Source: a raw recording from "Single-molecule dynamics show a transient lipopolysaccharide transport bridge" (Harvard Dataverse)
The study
The authors label one subunit of the machine (LptA, B, C, D or E) with a dye in bacteria, inferred to be live Escherichia coli, and film single molecules by TIRF, which lights only the cell side next to the coverslip. These proteins carry LPS from the inner to the outer membrane.

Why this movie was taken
It is one of many recordings made to track molecules with and without perturbation. LptA, the periplasmic subunit, is labelled (yellow to white; exact dye unknown). The cells carry arabinose-inducible LptC(G153R), a mutant with disrupted binding to LptA; this is the uninduced control, inferred from the file name. Blue shows cell bodies from one inverted phase-contrast still taken about 21 s earlier and repeated in every frame, so it cannot show change and may be offset. No stimulus is recorded. 150 frames, 0.10 s apart (0 to 15.2 s), start a 41 s recording; the crop is a spot-rich 30.7 µm square, 0.080 µm per pixel. Smoothed, background-subtracted, fixed contrast; bright objects saturate; no bleach or drift correction. Spots may bleach, blink or leave the lit zone; some may be dye on the glass.

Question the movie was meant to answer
How do labelled LptA molecules behave in cells without the mutant LptC induced, for comparison with induced cells?

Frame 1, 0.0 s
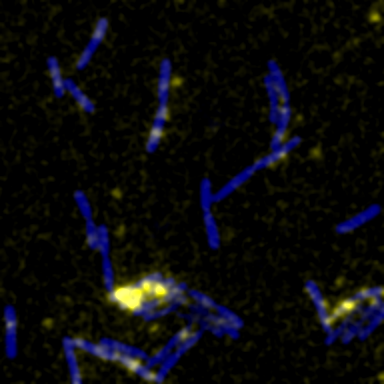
LptA is a soluble periplasmic protein that forms the middle of the LPS transport bridge. From other work, the ATP-driven LptB2FG complex pulls LPS out of the inner membrane and passes it to LptC. LPS then moves along the β-jellyroll grooves of one or more LptA subunits to LptD/E, which inserts it into the outer membrane. LptA's movement should report its binding state: a molecule held in a bridge should stay almost still, while a free one should cross the periplasm so fast that it blurs within a 0.1 s frame. Mutant LptC(G153R) would weaken the LptC–LptA joint. It is uninduced here, so bridges presumably assemble on normal LptC, giving the baseline for comparison.

At the start, labelled LptA is unevenly distributed. Several cells carry faint, discrete spots, such as those in the lower half of the long cell in the upper centre, whereas the isolated cell at the right is nearly dark. Much brighter patches sit in two cell clumps; they may be many molecules, or dye trapped in aggregates or damaged cells, so they cannot be read as single bridges. Spots away from any cell are probably dye on the glass. One frame cannot separate bound from mobile LptA; that depends on which spots persist in place.

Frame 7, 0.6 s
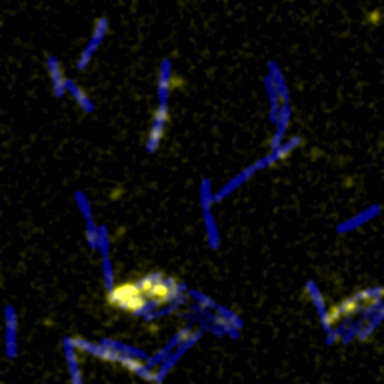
Some labelled LptA stays put for at least 0.6 s, which suggests it is attached to something fixed. In the long upper-centre cell, the two spots in the lower half keep their places to within about the blur of a spot, while their brightness flickers. From typical diffusion of periplasmic proteins, a free LptA would probably wander a micrometre or more in this time. Binding in a bridge, to LptC or LptD, fits that stability, and normal LptC should be available here. However, the off-cell spots, probably dye on the glass, also stay in place, so immobility alone does not prove a bridge.

LptA signal in the two bright clumps shifts among neighbouring patches from frame to frame without a steady direction. This could be mobile molecules crossing, or blinking of many overlapping dyes; saturation hides which. There is no clear trend in total LptA signal yet, and 0.6 s is too short to measure how long binding lasts.

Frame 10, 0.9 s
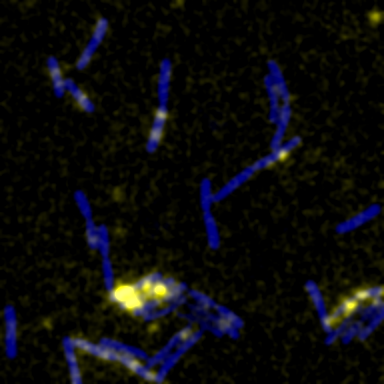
One anchored LptA site gains signal abruptly, as expected if a second molecule were caught beside one already held there. The thin diagonal cell has carried a weak, fixed focus since the start, near where the curved cells touch it. At 0.7 s that focus nearly doubles within a single frame, and it stays compact and bright to 0.9 s. LptA docking onto LptC or LptD could do this by stopping the motion that blurs it. A dye recovering from a blink, or a molecule entering the lit zone, would look the same, so capture is only a guess until the extra signal is seen to persist.

The two spots in the upper-centre cell hold their places, extending their attachment to at least 0.9 s. Off-cell signals are less uniform than I suggested: the one beside this cell fades at 0.7 s and is gone by 0.8 s, and another near the isolated right-hand cell has faded by 0.9 s, while the brightest, far from any cell, stays. The clumps still fluctuate without a trend.

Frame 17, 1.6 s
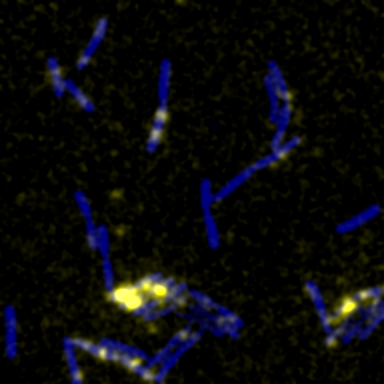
LptA's stationary stays now show an end as well as a beginning. The extra signal on the thin diagonal cell holds from 0.7 to 1.4 s, then falls in one frame at 1.5 s back to the weak focus that was there before, so the candidate captured molecule was held for about 0.8 s while its neighbour stayed. That persistence makes a passing overlap less likely. Release from LptC or LptD fits, because a freed LptA would blur out of sight within a frame, but bleaching or blinking would give the same single step. The brightest off-cell spot, probably dye on the glass, is lost between 1.0 and 1.1 s, so dye loss alone can end a spot on this timescale; it no longer serves as a lasting immobile reference.

The two LptA sites in the upper-centre cell persist to 1.6 s despite flicker, consistent with longer attachment or repeated occupancy. From 1.4–1.5 s, spots strengthen on the curved cells and in the lower-left chain, possibly new captures or dye recovery. Signal loss at one site and gain elsewhere suggests turnover, but does not show the same LptA moving between sites.

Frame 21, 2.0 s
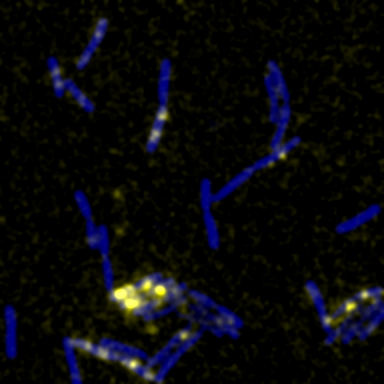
LptA's brightest sites lose signal over this interval while fixed foci remain in place, as if several labelled molecules shared one patch and some dropped out. In the right-hand clump, the saturated patch shrinks to a compact spot by 1.8 s and then holds its position to 2.0 s, while the brief signal at the clump's lower tip fades away. In the large clump, the merged patch resolves into separate foci by 1.9–2.0 s. Bleaching or blinking under steady illumination is probably the simplest cause, but mobile LptA leaving would look similar.

On the thin diagonal cell, LptA keeps only its original weak focus, flickering in place to 2.0 s; the extra molecule does not come back, so neither rebinding nor a short dye blink has shown itself there yet. The curved-cell spot, which I suggested as a new capture, is gone by 1.7 s, too brief to support binding. Both upper-centre LptA sites persist to 2.0 s, still the best candidates for bridge-bound molecules.

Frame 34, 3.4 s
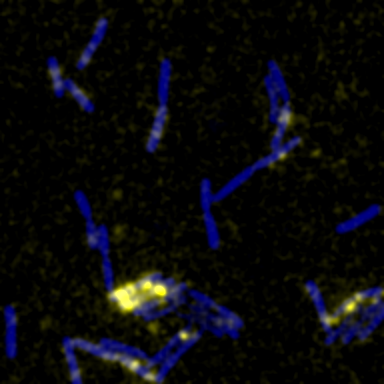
LptA's two upper-centre sites behave differently, as expected if each holds separate molecules. The upper focus is lost between 2.3 and 2.5 s without visibly spreading first. The lower one drops by about a third at 2.2–2.3 s, then stays faint but fixed to 3.4 s, with weaker signal along the lower half of the cell around it. A released LptA would blur out of sight within a frame, so release from LptC or LptD fits the upper loss, but bleaching or blinking fits too. The step in the lower site suggests that one of at least two labelled molecules there went dark or left.

On the curved cells, LptA appears along one side at 2.7–3.0 s and, by 3.4 s, as a broader patch roughly 1.5–2 µm away. It may have moved, or two molecules may have taken turns. LptA on the thin diagonal cell keeps its site at the weak level, another candidate for long or repeated binding.

The clumps regain part of the signal they lost by 3.4 s, so permanent bleaching alone cannot explain the earlier loss; blinking or exchange with mobile LptA probably adds to it.

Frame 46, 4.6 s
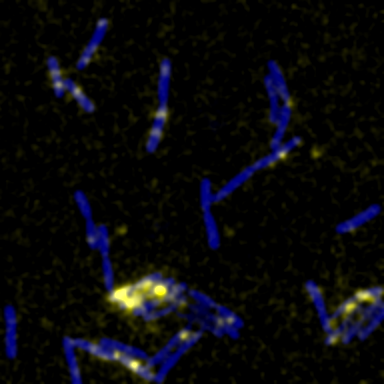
LptA keeps returning to a few fixed places, as expected if docking sites in the envelope are reoccupied or bound dyes blink. In the upper-centre cell, the upper focus is back by 3.6–3.7 s, within about 0.1 µm of where it was lost, and is still present at 4.6 s, while the lower focus has stayed throughout. On the thin diagonal cell, LptA brightens in place at 3.5–3.8 s, dims around 4.0 s and recovers by 4.4 s. One focus in the lower-left chain also stays put, making it another candidate for bridge-bound LptA. A weaker focus where the slim cell meets the right clump, fixed since the start, is lost within a frame or two at 4.1–4.2 s, so even a four-second stay can end abruptly.

Other LptA signals are brief or mobile. In the isolated right-hand cell, a spot appears at 3.7 s, dims after 4.0 s and by 4.6 s is faint and about 0.4 µm nearer the cell end, perhaps one slowly moving molecule. On the curved cells, the broad patch is lost by 3.6 s, arguing against stable capture.

The large clump keeps one saturated focus fixed while neighbouring LptA signal rearranges, probably an immobile cluster beside mobile or blinking molecules.

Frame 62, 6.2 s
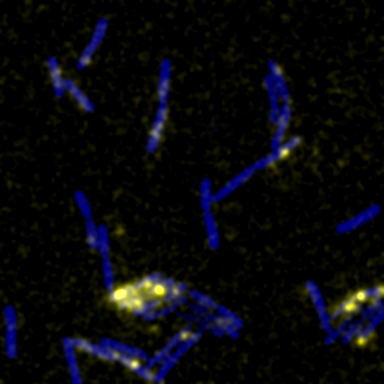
LptA now shows two patterns side by side: long-lived or repeatedly filled sites, and short stays elsewhere. On the thin diagonal cell, the weak focus fades further by 5.4 s, then a brighter LptA spot switches on within one frame at 5.8 s and stays to 6.2 s. It sits about 0.4 µm from the old focus, so it is probably a different molecule captured nearby rather than the old dye recovering. In the lower-left chain, one LptA focus keeps its place throughout while flickering, strengthening its case as bridge-bound.

The upper-centre cell's two LptA sites part ways: the upper focus is lost by 5.4 s while the lower persists, so they turn over independently, by release or dye loss.

On the curved cells, a compact LptA spot is strong at 5.4–5.7 s and faint by 6.2 s, perhaps a brief capture. It probably did not move to the brightening diagonal-cell site, since separate cells do not share a periplasm. In the isolated cell, faint LptA shows again at 5.0–5.3 s close to where it was last seen.

In the right clump, one upper-edge LptA focus stays fixed, while a bright spot switches on at the lower edge in a single frame at 6.2 s; arrival and unblinking remain indistinguishable.

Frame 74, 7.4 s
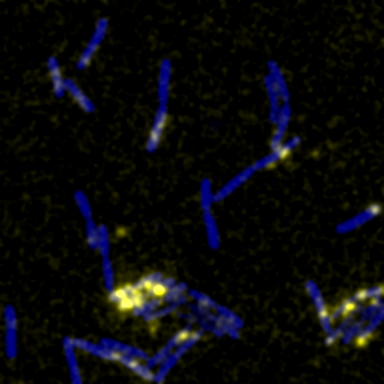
LptA goes on holding some fixed sites, loses another, and shows up abruptly in cells that had looked almost empty. The lower-left chain focus, in place since the start, loses signal from 7.1 s and is weak by 7.4 s, so this bridge candidate had lasted about 7 s when it was released or its dyes went dark. In the isolated right-hand cell, LptA appears about half a micrometre from one pole at 7.0 s and shifts to the pole as a bright spot by 7.4 s, as one slowly moving molecule could. In the slim cell beside the right clump, LptA appears at the lower tip by 7.0 s and remains there, and a second spot lights up mid-cell at 7.4 s. Free LptA, too blurred to see, may have been slowed by binding, but dye recovery is equally possible; the new spots have not yet been seen to last.

In the right clump, the lower-edge LptA focus stays in place for at least 1.2 s, so it was more than a passing molecule. LptA on the thin diagonal cell stays bright at its new position, with signal spreading toward the nearby tip around 7.0 s and gone from there by 7.2 s, perhaps a second molecule passing. An off-cell spot beside the left-hand cells also flickers in place, so a signal recurring at one site does not by itself demonstrate rebinding.

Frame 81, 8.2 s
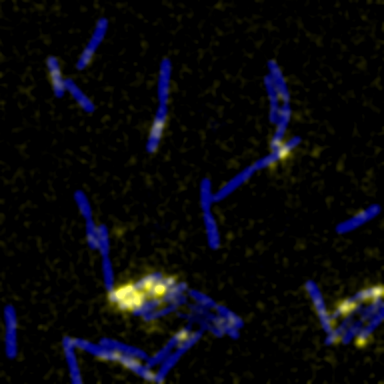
LptA shows a third behaviour here, slow movement, beside its fixed sites and brief stays. In the isolated right-hand cell, LptA leaves the pole after 7.6 s and is seen at intermediate positions in successive frames, ending about 1.2 µm inward at 8.1 s. Because this cell carries so little signal, one molecule creeping along the cell is more likely than two taking turns. Free periplasmic LptA should move too fast to follow like this, so it was probably slowed by a partner, perhaps LptC in the fluid inner membrane, rather than fixed in a bridge.

In the slim cell, mid-cell LptA peaks at 7.5 s, stays near that site to 8.0 s and then spreads faintly. The lower-tip LptA lasts less than a second in all. Both may be short bindings, but dye loss could end them as well.

The right clump's lower-edge LptA dims partly at 7.7–7.8 s and recovers in place, extending its stay to about 2 s and favouring an anchored molecule or cluster with a flickering dye. LptA on the thin diagonal cell also holds its site.

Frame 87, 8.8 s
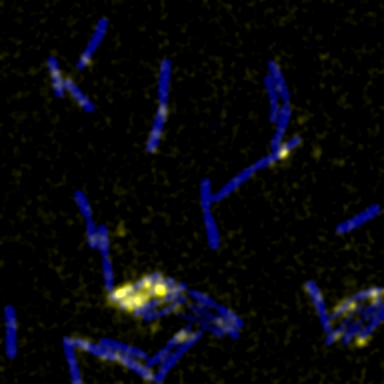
LptA keeps some anchored sites, but one of the longest-held ones gives way. In the right clump, the upper-edge focus, in place since the start of the recording, weakens at 8.4–8.5 s while the brightest signal shifts up to about 0.9 µm along the same cell, and both are faint by 8.8 s. Release into the periplasm would spread signal along the cell like this, though loss of the anchored dyes beside a second molecule fits too. The clump's lower-edge LptA holds, now for about 2.6 s. On the thin diagonal cell, LptA stays at its site as the fainter signal at the adjoining curved-cell tip disappears by about 8.5 s. The two cells have separate periplasms, so this was probably a different molecule leaving or going dark, not LptA gathering into the site.

In the large clump, the broad saturated LptA patch at the left end breaks into two foci from 8.5 s, beside the third focus that has not moved. Losing mobile or blinking molecules between fixed clusters would do this, though earlier recoveries warn against reading it as permanent bleaching.

The upper-centre cell's lower LptA focus fades into weak signal along the cell, with a faint focus nearer mid-cell at 8.8 s. Release and brief rebinding would fit, as would dye loss plus a second molecule. The isolated cell's inward focus is gone by 8.3 s, another short stay.

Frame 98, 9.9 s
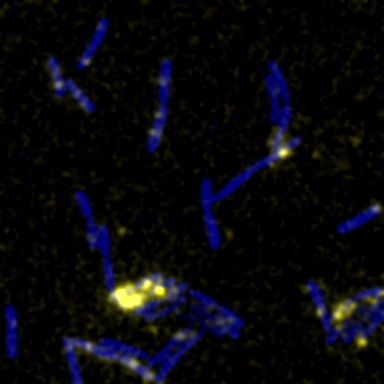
LptA refills the large clump's left end: the two foci separated at 8.8 s are bridged by rising signal from 9.0 s and form one broad saturated patch by about 9.4 s, which stays to 9.9 s. Recovery within half a second rules out permanent bleaching as the sole cause of the earlier thinning; mobile LptA returning or dark dyes recovering both fit. The neighbouring third focus does not move.

Anchored LptA persists on the thin diagonal cell and at the right clump's lower edge, now for almost 4 s there. Signal reappears in the adjoining curved-cell tip by 9.9 s while the diagonal-cell site stays bright, again pointing to separate molecules.

In the upper-centre cell, LptA takes up a new fixed site in the upper half at 8.9 s and holds it to 9.9 s, a fresh capture candidate on the far side of the constriction from the earlier foci. In the lower half, a spot near the lower pole lasts only from about 9.2 to 9.4 s, probably transient binding or a blink. The isolated cell gains polar LptA from 9.7 s, too recent to call captured.

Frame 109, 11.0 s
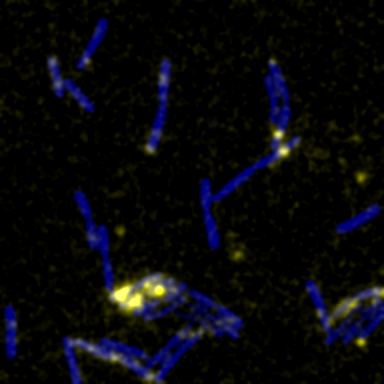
LptA now occupies two neighbouring sites at once where the diagonal and curved cells meet. The diagonal-cell focus stays bright throughout, while the diffuse LptA in the curved-cell tip condenses into its own spot by 10.3 s and, despite dimming, is still there at 11.0 s. Holding both foci about 1.4 µm apart supports separate molecules in separate periplasms; the newer one is a good capture candidate, though dye recovery also fits.

In the right clump, LptA leaves its bright patch near the left side by 10.3 s, flickers inside the clump, then lines the upper-edge cell by 11.0 s, as mobile molecules spreading along one periplasm might. The lower-edge focus has lasted about 5 s, but it sits at the margin of the cell outline, so dye on the glass remains possible.

The large clump's broad patch again resolves toward two foci, so this change is reversible. The isolated cell's polar LptA is gone by 10.1 s, too brief for stable capture. New off-cell spots at 10.6 and 11.0 s show that sudden appearance needs no periplasmic docking.

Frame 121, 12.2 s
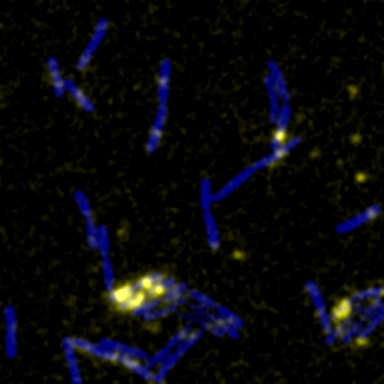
LptA on the diagonal cell ends a long stay: the bright spot that has held since 5.8 s is lost within a single frame at 12.1 s, after about 6.3 s. The loss matches the size of the gain that began the stay, as expected for one labelled molecule that either let go or whose dye went dark. Fainter LptA remains about 0.4 µm away, so a second molecule probably shares this stretch of envelope. The curved-tip focus weakens around 11.2–11.6 s and then recovers. Independent timing at fixed positions supports anchored molecules in separate cells.

LptA in the right clump reverses its spread: it lines the upper-edge cell until about 11.8 s, then thins there while a bright patch builds at the left side between 12.0 and 12.2 s. That fits mobile LptA exchanging along a shared periplasm and then gathering, but many dyes blinking in overlapping cells could mimic it.

Faint LptA also settles at the lower pole of the cell touching the diagonal one, from 11.3 to 12.2 s, a possible new capture, and the upper-centre cell's upper-half focus holds throughout. The isolated cell's LptA shows only briefly, near the pole at 11.2 s and again from 11.9 s, when it starts farther inward and shifts toward the pole by 12.2 s. Two off-cell spots persist equally long, so duration alone still cannot identify bridges.

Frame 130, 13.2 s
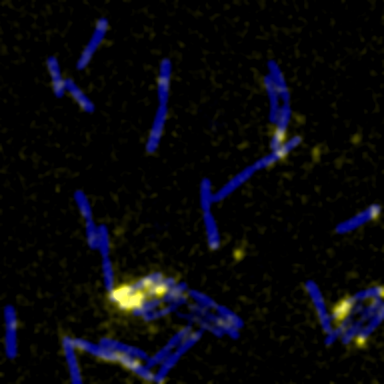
LptA keeps visiting one end of the isolated cell, but not one exact spot, so slow wandering near the pole explains it better than a single docking site. The signal is gone by 12.4 s, returns by 12.9 s and persists to 13.2 s, about half a micrometre or more from the tip and a little closer to it than at 12.2 s. A single anchored, blinking dye should come back to the same place within a smaller error.

LptA at the lower pole of the cell touching the diagonal one, despite flicker, has now lasted almost 2 s, strengthening that capture candidate. The upper-centre cell's upper-half LptA also holds for most of this interval, now for over 4 s. At the junction, LptA dims in the curved-cell tip at 13.2 s while the fainter diagonal-cell focus remains, again suggesting separate anchored molecules.

In the right clump, LptA's left-side patch tightens at 12.4–12.5 s, weakens by 12.9 s and broadens again, fitting reversible exchange or blinking; the edge focus lasts about 7 s. Two off-cell spots vanish between 12.6 and 12.9 s, so dye loss alone can mimic release.

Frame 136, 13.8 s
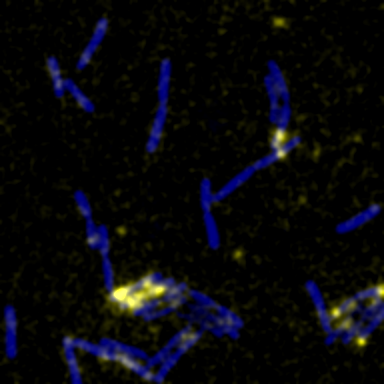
LptA leaves three places where it had seemed held. In the upper-centre cell, the upper-half focus is lost at 13.3–13.4 s after a steady stay of about 4.4 s. At the lower pole of the cell touching the diagonal one, LptA is still visible at 13.6 s and gone by 13.7–13.8 s, ending a flickering stay of about 2.2 s. In the isolated cell, LptA near the pole weakens from 13.3 s and is almost gone by 13.8 s. Release from LptC or LptD would fit all these losses, as would bleaching or a dark period, so they set no limit yet on how long LptA stays attached.

At the junction, LptA in the curved-cell tip recovers at its old place by 13.5 s, while the diagonal-cell focus stays, so the dimming at 13.2 s was not a lasting release.

In the right clump, LptA's left-side patch contracts to a spot at 13.5 s, then breaks into weaker foci as signal appears along the upper-edge cell. This repeats the earlier spreading and again fits mobile exchange or blinking; the lower-edge focus remains fixed. An off-cell spot appearing around 13.5–13.6 s cautions against reading sudden arrivals as docking.

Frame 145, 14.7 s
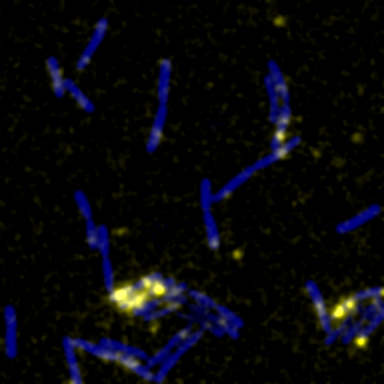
LptA in the right clump concentrates twice at the same pair of sites, which favours fixed sites over chance gathering. Two strong foci stand at the left end of the upper-edge cell at 14.1 s. Their signal weakens into a line along the cell by 14.3–14.4 s, and both foci are back in place at 14.7 s. Mobile LptA could leave and rebind there, or anchored dyes could blink. The lower-edge focus stays put for nearly 9 s.

LptA is back at the lower pole of the cell touching the diagonal one by 14.3 s and still there at 14.7 s. The loss at 13.7 s may therefore have been a dark period of a molecule that never left, though a second LptA could have bound.

At the junction, diagonal-cell LptA holds its site. The curved-tip focus narrows and dims as fainter LptA appears farther along the curved cells at 14.5–14.7 s, perhaps partial release or a different molecule. The isolated cell's pole gives only a faint, brief signal at 14.5 s.

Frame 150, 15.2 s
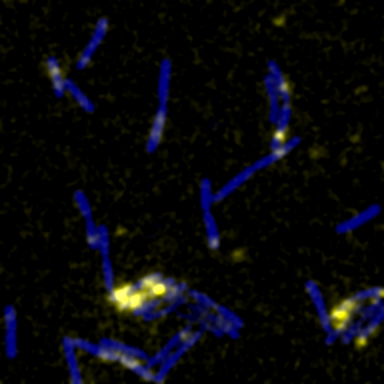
LptA ends the sequence still mixing fixed sites with short stays. In the upper-centre cell, LptA forms a focus in the lower half to 15.1 s, then stretches along that half by 15.2 s. Release into mobile motion would do this within a frame, but a second molecule could too. On the curved cells, LptA brightens as a spot far from the tip at 14.8 s, holds to 15.1 s and is weaker and slightly shifted at 15.2 s, perhaps a brief capture. The curved-tip and diagonal-cell sites keep their places, the latter dimmer, and the touching cell's polar LptA also persists.

In the right clump, the paired foci merge into one broad patch by 15.1–15.2 s, so their separation was again temporary. The lower-edge focus dims in place, as does an off-cell spot, so dye loss is plausible.

For uninduced cells, this suggests both long-lived or reoccupied LptA sites and transient ones. Fixed sites fit bridge binding, but blinking, overlapping molecules and dye on the glass prevent measuring true residence times here.

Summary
LptA forms the periplasmic middle of the bridge that carries LPS to LptD/E in the outer membrane. An LptA held in a bridge should stay still, while free LptA should blur within one frame. In these uninduced cells LptA showed fixed sites, brief stays and some slow movement. In the upper-centre cell, the upper of two sites was lost at about 2.4 s, returned at 3.6 s and was lost again by 5.4 s, while the lower one dimmed at about 2.3 s but stayed; a third site, in the upper half, held from 8.9 to 13.3 s. The diagonal cell carried a weak focus from the start, and a brighter LptA about 0.4 µm away held from 5.8 to 12.0 s, arriving and ending in single frames. A site in the neighbouring curved-cell tip formed by 10.3 s and lasted to the end. LptA in the isolated cell made only short visits, one of them moving along the cell. LptA in the two clumps spread and regathered repeatedly, as mobile molecules or blinking dyes would. Labelled LptA signal in the cells fell by roughly a fifth over the recording, and two other uninduced recordings lost about 14–30%, so some bleaching is likely, partly hidden by recoveries and arrivals.

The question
Partly. Without induced mutant LptC, LptA shows long-lived or reoccupied fixed sites alongside shorter stays. The diagonal-cell site at 8.2 and 11.0 s, and the curved-tip site at 12.2 and 15.2 s, fit LptA bound to LptC or LptD. The isolated cell shows the short stays: LptA is inward at 8.2 s, near the pole at 12.2 s and absent at 15.2 s. The movie does not prove these are bridges, because off-cell dye also stays put, blinks and disappears in single steps. Stillness also need not mean both membranes are linked: in other work, single outer- and inner-membrane proteins of E. coli stay confined within about 0.2–0.3 µm (PMC5147803), so LptA on one partner alone could look fixed. The movie gives no true residence times or bound fraction, since dye loss can end a stay and fast LptA is blurred. Without a matched set of induced cells, any effect of the mutant remains open.

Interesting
1. LptA in the upper-centre cell mostly occupies the lower half for the first 8 s, then from 8.9 to 13.3 s a separate focus holds in the upper half. A constriction lies between the halves, and a nearly closed septum may divide the periplasm. Low confidence. Test: stain the membrane and bleach periplasmic GFP in one half.

2. LptA in the isolated cell moved about 1.2 µm from the pole inward between 7.4 and 8.1 s through intermediate positions, slower than free periplasmic LptA should, and its later visits scatter around the pole. It may have been carried by a mobile partner such as LptC with LptB2FG, although two molecules could mimic one. Low confidence. Test: faster two-colour tracking of LptA with LptB or LptD.

3. LptA signal differs greatly between cells, with saturated clumps beside nearly dark cells throughout. Expression, labelling or envelope damage may vary, and overlapping cells add signal. The difference is clear; its cause is not. Test: measure total LptA per cell with a fluorescent fusion, alongside a viability dye and an unlabelled-strain dye control.

